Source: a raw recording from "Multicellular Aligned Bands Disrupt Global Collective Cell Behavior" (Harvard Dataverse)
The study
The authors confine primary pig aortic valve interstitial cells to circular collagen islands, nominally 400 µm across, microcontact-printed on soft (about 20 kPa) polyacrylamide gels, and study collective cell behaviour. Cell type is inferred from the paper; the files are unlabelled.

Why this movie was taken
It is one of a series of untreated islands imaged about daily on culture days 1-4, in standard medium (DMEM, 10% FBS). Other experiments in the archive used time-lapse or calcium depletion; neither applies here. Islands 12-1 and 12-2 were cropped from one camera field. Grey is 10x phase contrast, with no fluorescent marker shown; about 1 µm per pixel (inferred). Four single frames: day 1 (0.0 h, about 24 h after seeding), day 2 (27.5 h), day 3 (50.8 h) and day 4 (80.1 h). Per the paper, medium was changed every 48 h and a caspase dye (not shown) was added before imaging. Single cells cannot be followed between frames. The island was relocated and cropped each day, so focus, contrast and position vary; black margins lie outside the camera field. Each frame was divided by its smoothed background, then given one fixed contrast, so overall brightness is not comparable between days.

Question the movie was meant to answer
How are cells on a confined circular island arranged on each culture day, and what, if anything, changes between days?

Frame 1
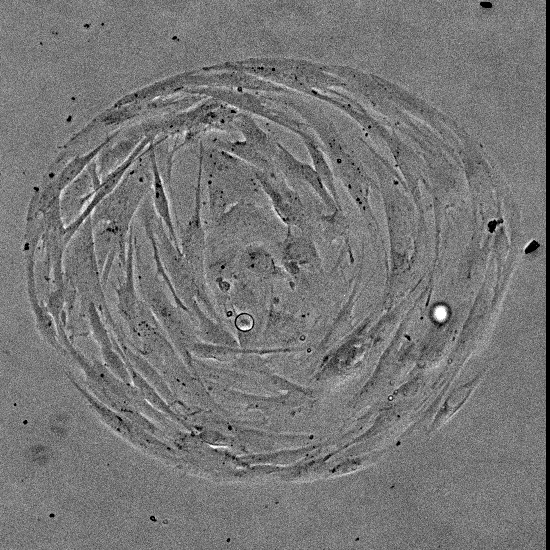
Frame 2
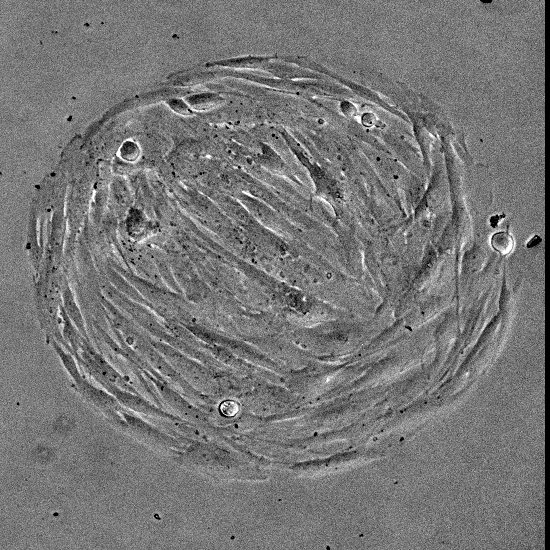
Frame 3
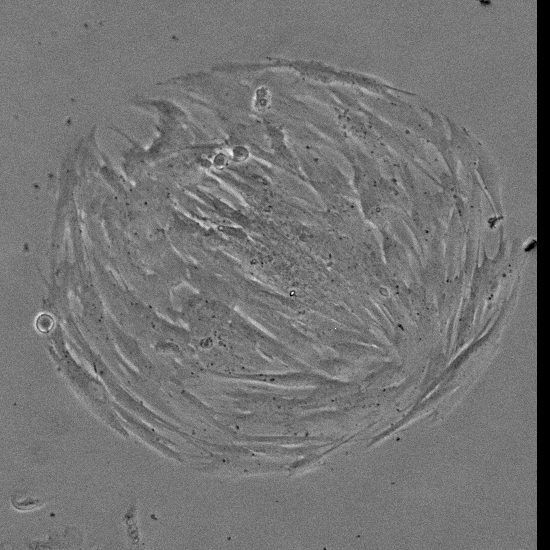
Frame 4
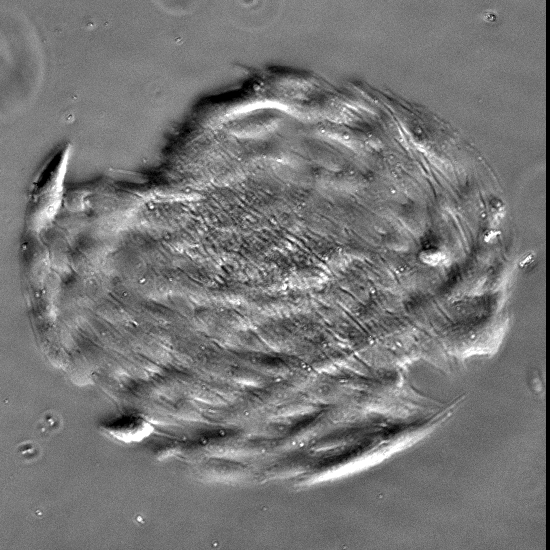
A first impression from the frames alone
Aligned sheet loses its rim mainly at the two opposite ends of its own axis. Interior cells share a diagonal axis by day 2 and keep it to day 4. The two largest rim failures on day 4 open at the two ends of that axis, while most of the flanks stay attached. Aligned contractile cells would act as a force dipole and load the end adhesions most, so orientation on day 2 might predict where a valve cell sheet detaches. The smaller lower-left break lies off the axis and counts against a strict rule.

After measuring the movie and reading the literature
Aligned cell sheets often tear at axis ends
In three of four patches of lined-up heart-valve cells, the patch came loose mainly near the two edges the cells point toward, an effect the authors of the study appear to have already reported.

What cannot be tested comes first: no force, adhesion, drug or death signal is in these files, so the cause of tearing is inferred. Four islands were counted and the claim goes no wider.

Valve interstitial cells are contractile and spindle shaped. On island 12-2 they lie mostly around the rim on day 1. By day 2 the interior shares a diagonal axis near 146°, kept on day 3 and, by fine striations but not by coarse texture, on day 4.

The rim then fails. An upper-left gap is open on day 3 and large on day 4; a lower-right gap appears between days 3 and 4. The two largest losses peak 10° and 2° from the axis ends. Smaller breaks lie well off axis. An automatic contour agrees, and registration shifts up to 10 px do not remove the effect.

Across islands, 3 of 4 have loss axes within about 15° of the day-2 axis. Island 25-2 is clearest: intact and aligned on day 2, it loses both ends by day 3 and ends as a concave-sided bridge held at its flanks. Island 10-1 notches within 11° of both ends, but a flawed corner sat at one of them from day 1, and it has smaller off-axis losses. Island 1-2 fails, with equal loss at ends and flanks and a loss axis 61° away.

No island is significant alone. Jointly p is 0.004 to 0.041 by window width; without 12-2, 0.014 to 0.10. The day-1 axis predicts about as well as day 2, so the claim that day 2 orientation is the predictor is too specific. The island's long axis does not predict loss jointly, although it fits two nearly round islands. Contours were hand drawn and unblinded.

The best reading is that cells pulling along a shared axis load the rim where the band ends, while flank cells parallel to the edge hold. Thin cover or death near the ends, and print flaws in single islands, remain possible.

The source could not be opened. Its title is about aligned bands, and its archive lists traction force with banding. I recall, unconfirmed by any tool, that its abstract reports enhanced traction at band endpoints, enough to detach aggregates. The nearest paper opened shows aligned fibroblast sheets contracting most along their axis. The finding is real in 3 of 4 islands but very probably the authors' own; only the angular forecast might add something, and four islands cannot establish it.

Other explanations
1. Print shape or rim flaws set the weak spots. About 12%. For: 12-2 is elongated (1.15), and in 10-1 a particle and irregular corner sit at the left notch site from day 1. The island long axis fits the loss axis in 25-2 (2-4°) and, better than the cell axis, in 1-2 (13°), although those islands are almost round (1.04), so the long axis is poorly defined. Against: it misses in 12-2 (42°) and 10-1 (50°), and jointly p = 0.14-0.25.

2. Local thinness, poor cover or cell death at converging points near the axis ends, force secondary. About 15%; may combine with the favoured account. For: on day 2 the upper-left rim of 12-2 is thin beside a flat, cell-poor patch. Against: 25-2 is densely covered at both ends on day 2. Death is untestable here.

3. Chance. About 5%: n = 4, and p depends on window width and on whether 12-2 is included.

4. Image processing or contour artefact. Under 3%. Single frames, no projection or averaging; background division changes contrast, not outline, and gaps show bare background with free tips. Cropping and daily relocation could shift the ellipse, but shifts up to 10 px do not remove the effect in the three islands tested, and intact day-2 outlines show at most a small bias (12-2 only). One frame a day means the order and speed of tearing within a day are unseen.

5. Medium change or handling triggers detachment. May set the time, not the two ends. Untestable here.

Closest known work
Nearest paper opened: PMC13274700 (passages). Aligned 3T3 sheets contract most along their director once released from PDMS; peeling starts at sample edges. Same: strongest contraction along the alignment axis. Differs: large striped slabs released by scalpel; which part of a circular rim fails is not addressed in the passages read. Left as new relative to it: rim loss near both axis ends on confined discs in 3 of 4 islands.

PMC10334361 (source; not openable). Same cells, islands and bands; by recalled abstract also raised traction and detachment at band ends. Left as possibly new: only the per-island angular forecast.

PMC8478414 (opened, passages). Contractility-dependent radial alignment of fibroblasts on discs; cites active dewetting. Differs: rigid substrate, no bipolar detachment in passages read.

PMC10778193 (opened, passages). Same laboratory, valve cell spheroids; background only.

PMC5988777 (not opened). Intrinsic stress in myofibroblast sheets; related mechanics.

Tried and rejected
First automatic mask: included margins and debris; second kept only as an independent check. Coarse tensor on day 4: misled by shaded relief. 12-2 alone: not significant. 1-2 does not repeat and was not dropped; its sharper notches lie 12-20° from the ends, but that reading was chosen after looking. Island long axis as predictor: not significant jointly. Day-2 specificity: not supported. Sister island 12-1 not available. No unaligned control, EDTA or time-lapse movie was listed. Searches gave no openly readable report of bipolar rim failure.

